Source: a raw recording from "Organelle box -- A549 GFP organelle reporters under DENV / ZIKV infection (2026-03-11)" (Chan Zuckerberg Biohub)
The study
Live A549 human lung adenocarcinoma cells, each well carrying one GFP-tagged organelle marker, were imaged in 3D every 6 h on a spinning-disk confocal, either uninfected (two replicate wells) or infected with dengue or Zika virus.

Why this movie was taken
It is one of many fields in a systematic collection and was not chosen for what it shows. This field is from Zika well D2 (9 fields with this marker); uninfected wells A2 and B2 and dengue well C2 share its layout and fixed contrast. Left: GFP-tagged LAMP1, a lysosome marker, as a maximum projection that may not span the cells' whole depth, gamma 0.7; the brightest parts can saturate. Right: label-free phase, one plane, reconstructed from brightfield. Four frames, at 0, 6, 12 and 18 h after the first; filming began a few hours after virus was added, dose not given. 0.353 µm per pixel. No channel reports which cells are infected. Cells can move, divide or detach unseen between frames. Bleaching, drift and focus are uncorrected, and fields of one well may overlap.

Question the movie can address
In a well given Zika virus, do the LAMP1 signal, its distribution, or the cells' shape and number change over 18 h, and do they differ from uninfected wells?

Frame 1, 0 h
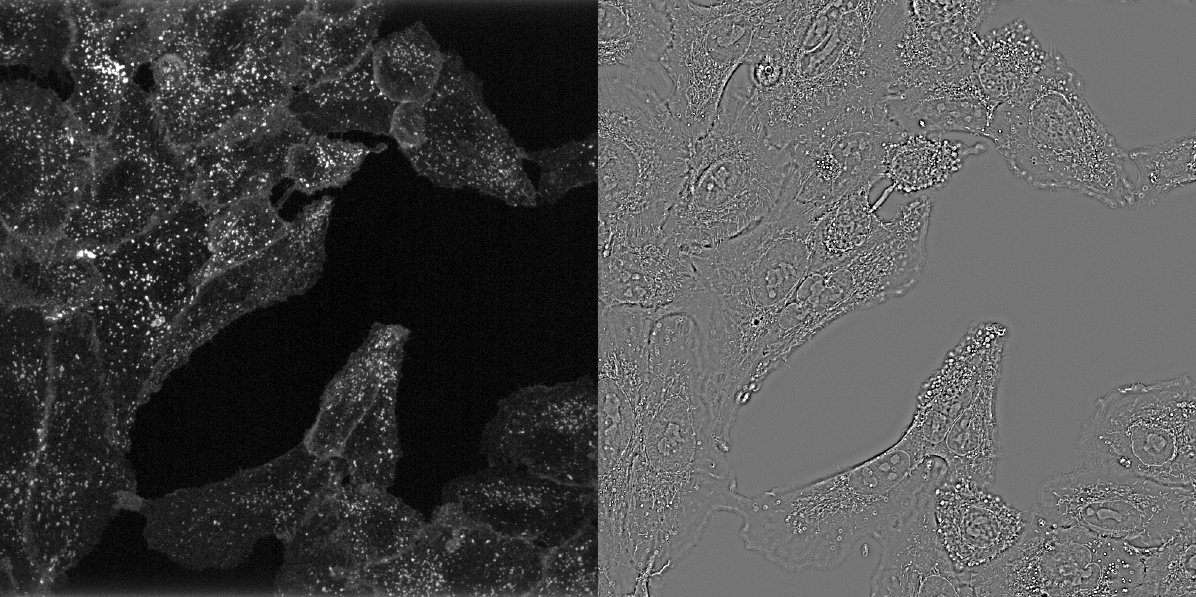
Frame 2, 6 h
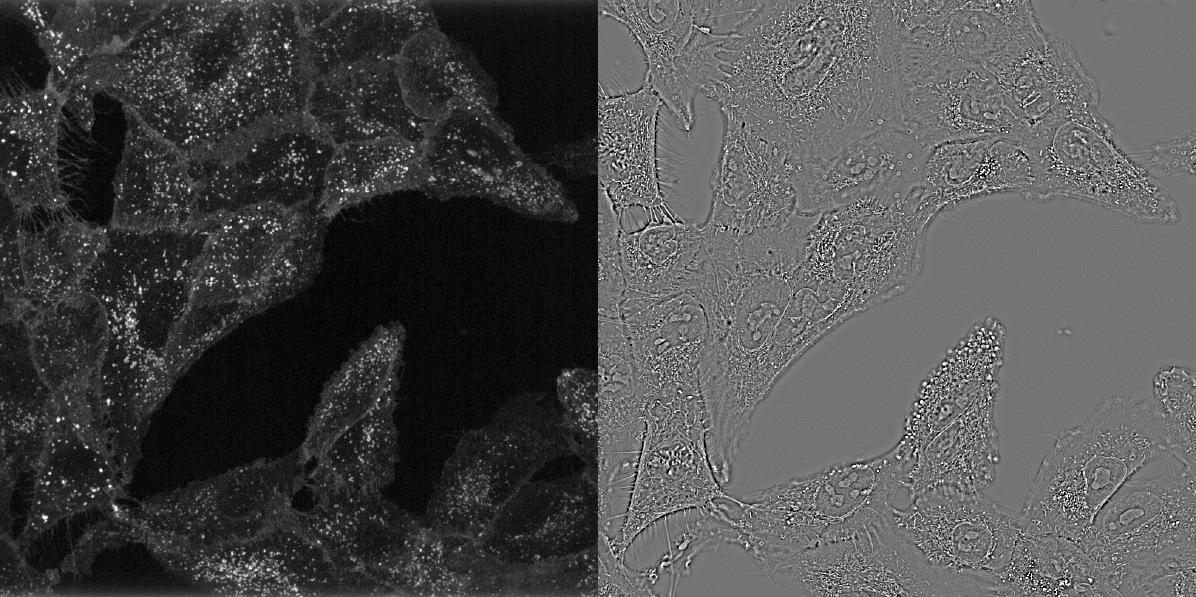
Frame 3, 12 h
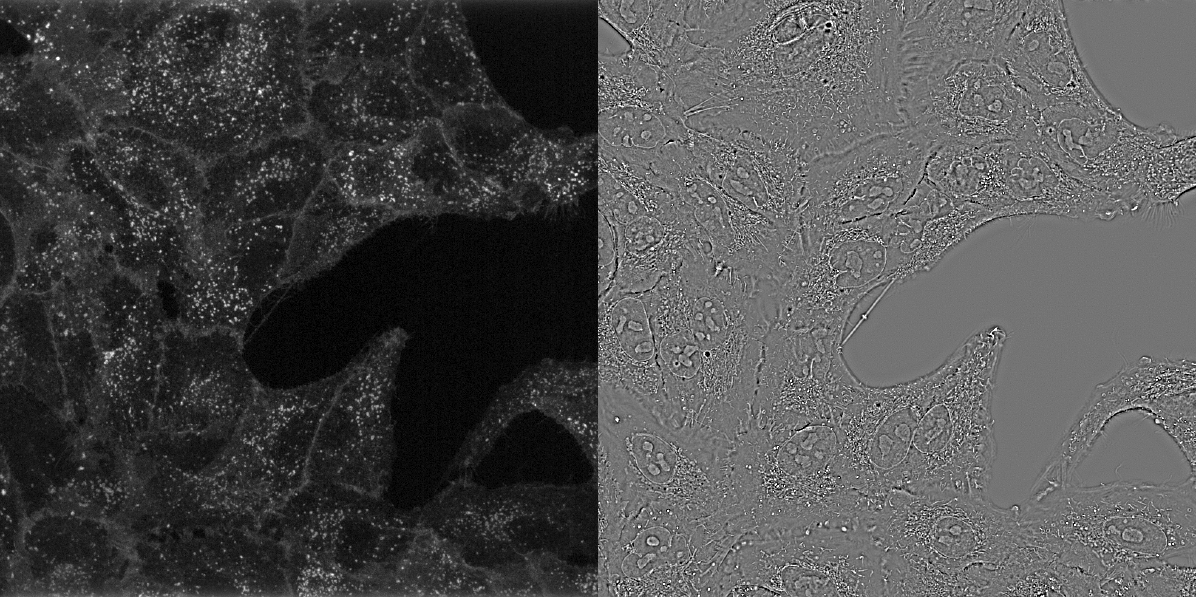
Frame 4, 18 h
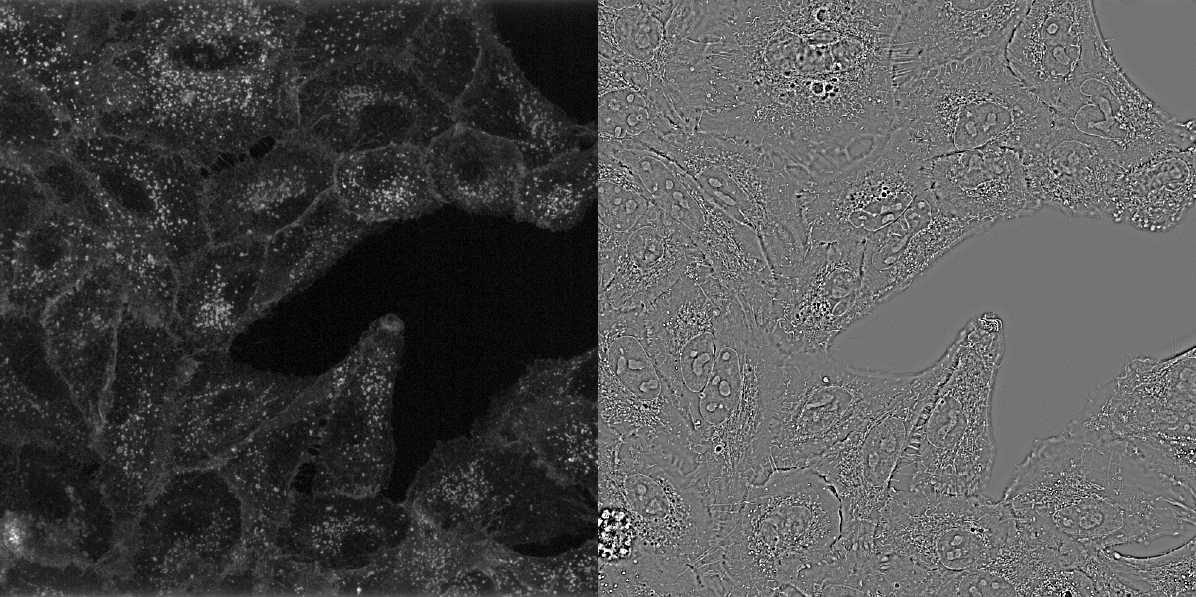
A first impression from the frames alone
Round phase-dark bodies appear and grow near the nucleus without a LAMP1 rim. Frames: a few small bodies lie beside the nucleus at 12 h. By 18 h they are more numerous and larger, with no matching LAMP1 rims. Established knowledge: swollen lysosomes or late endosomes should carry LAMP1, and Zika can cause ER-derived vacuolation. Inference: lipid droplets or ER-derived vacuoles are more likely than lysosomes. The notes found no comparable clusters in the uninfected fields examined, but this is one cell in one Zika well with unknown infection status.

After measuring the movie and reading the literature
Fluid-like bubbles appear beside one cell's nucleus
In one large cell from a Zika-treated well, a few round watery-looking bubbles appeared between 6 and 12 h and were more numerous, with the largest bigger, at 18 h; similar bubbles occur in dengue-treated and uninfected cells, and what they are was not tested.

The strongest claim is small: in 1 cell of 1 Zika-well movie, round phase-dark bodies sit by the nucleus at 12 h and are more numerous, with the largest bigger, at 18 h. They are clear by eye; the largest is about 3.5 µm across. A fixed-box count gives 2, 0, 2 and 6 dark components at 0, 6, 12 and 18 h. It supports a rise to 18 h but not a first appearance at 12 h, because 0 h has as many; those at 0 h were not identified. Phase contrast was also highest at 18 h, and one phase plane without focus correction can hide or reveal bodies. Individual growth is not shown.

The decisive tests cannot be run here: no ER, lipid, fluid-uptake or viral marker was imaged. Nucleoli and granules are bright, so dark bodies are probably less dense than cytoplasm. That argues against lipid droplets, which have high refractive index, and fits fluid vacuoles, whose source is open.

LAMP1 narrows this only a little. None of 10 bodies in the cell has a rim above nearby random positions. The same test found one in 4 of 7 bodies chosen elsewhere, including an uninfected cell, but missed two that look ringed by eye. The LAMP1 image is a maximum projection, so puncta above or below can mask a rim or imitate one, and it may not span the cell. Against my endocytic reading, three dark bodies elsewhere in this movie lie on high LAMP1 while most of this cell's do not. I therefore hold endocytic vacuoles at 0.5 and ER-derived vacuoles at 0.3.

The bodies are not confined to Zika. Clear ones occur in 4 of 5 other movies opened, including one uninfected. Counts of 21, 6 and 3 give 0.43, 0.39 and 0.11 per 10,000 µm² in Zika, dengue and uninfected fields. Zika falls to 0.34 without this movie, and five of six dengue bodies form one group. Frames repeat, each virus has one well, density differs, judging was not fully blind, and two of the eight movies were identified only by folder number. A virus effect is untested. No multi-body group was seen in the two uninfected movies viewed whole.

No paper comes with the record. The nearest paper opened, PMC7508361, shows far stronger vacuolation in Zika-infected myoblasts at 48 h. What is left as new is one sparse, unexplained example in an A549 cell. A per-cell blind count with viral antigen, an ER-lumen marker and a fluid tracer would settle it.

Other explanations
1. ER-derived vacuoles of Zika-induced paraptosis-like vacuolation, about 0.3. FOR: a Zika-treated well, onset over hours, probably low density, no LAMP1 rim above chance in 10 of 10. AGAINST: a handful of bodies in one cell, not massive; single dark bodies also in dengue and uninfected wells; infection unknown. Untested: ER marker, viral antigen.
2. Phagosomes, autophagic vacuoles or engulfed debris, about 0.1. FOR: grey core in the largest; granular rounded cells nearby. AGAINST: most are uniformly dark.
3. Lipid droplets, about 0.05. AGAINST: droplets have high refractive index (PMC11166935) and should be bright here. Reversed contrast from defocus remains possible.
4. Imaging artefact or change of plane, about 0.05 for the bodies themselves. The apparent increase is more exposed: one phase plane, no focus correction, and highest phase contrast at 18 h.

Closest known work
Nearest opened: PMC7508361 (passages read): strong vacuolation in Zika-infected primary myoblasts by electron microscopy at 48 h. Same: vacuoles after Zika exposure. Differs: cell type, method, extent, time.
PMC9555206 (passages read): Zika-infected neural progenitors, vacuoles at 9-16 h, more at 72 h. Differs: cell type, electron microscopy, infection experiment with treatment.
PMC5470047 (Monel et al. 2017, massive vacuolization): tried, not in the open collection; known here only through papers citing it.
PMC6630673 (passages read): endolysosomal inhibitors and Zika in A549; passages returned do not describe vacuoles in untreated infected cells.
PMC11166935 (passages read): refractive-index imaging of SARS-CoV-2 infection; lipid droplets have high index. Differs: virus, organelle.
PMC9267113 (abstract only): drug-induced macropinosome-derived vacuoles in A549. PMC6169148 (abstract only): drug-induced phase-lucent macropinosomes. PMC13288479 (abstract only): Zika replication vesicles cluster beside the nucleus in A549.
Left as new: no mechanism; only one unstained A549 cell of unknown infection status with a few vacuole-like bodies.

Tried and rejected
- Threshold detector missed the target bodies; not used for counts.
- Centre-minus-ring detector and a looser version with 1,603 hits mostly picked blebs, edges and granular cells; replaced by 84 strong candidates, shuffled and judged by eye. Judging was not fully blind: I recognised the target's tiles.
- Registration from cell edges gave varying offsets up to 7 px; puncta cross-correlation gave about 1 px and was used.
- A faint LAMP1 ring seen by eye near the largest body did not exceed chance.
- My first report said the two dark components at 0 h were neighbour or outside texture; I had not established that, and withdraw it.
- Folders other3 and other9 were in /data without my opening them; identity (ZIKV_5, uninfected2_4) is inferred from numbering.

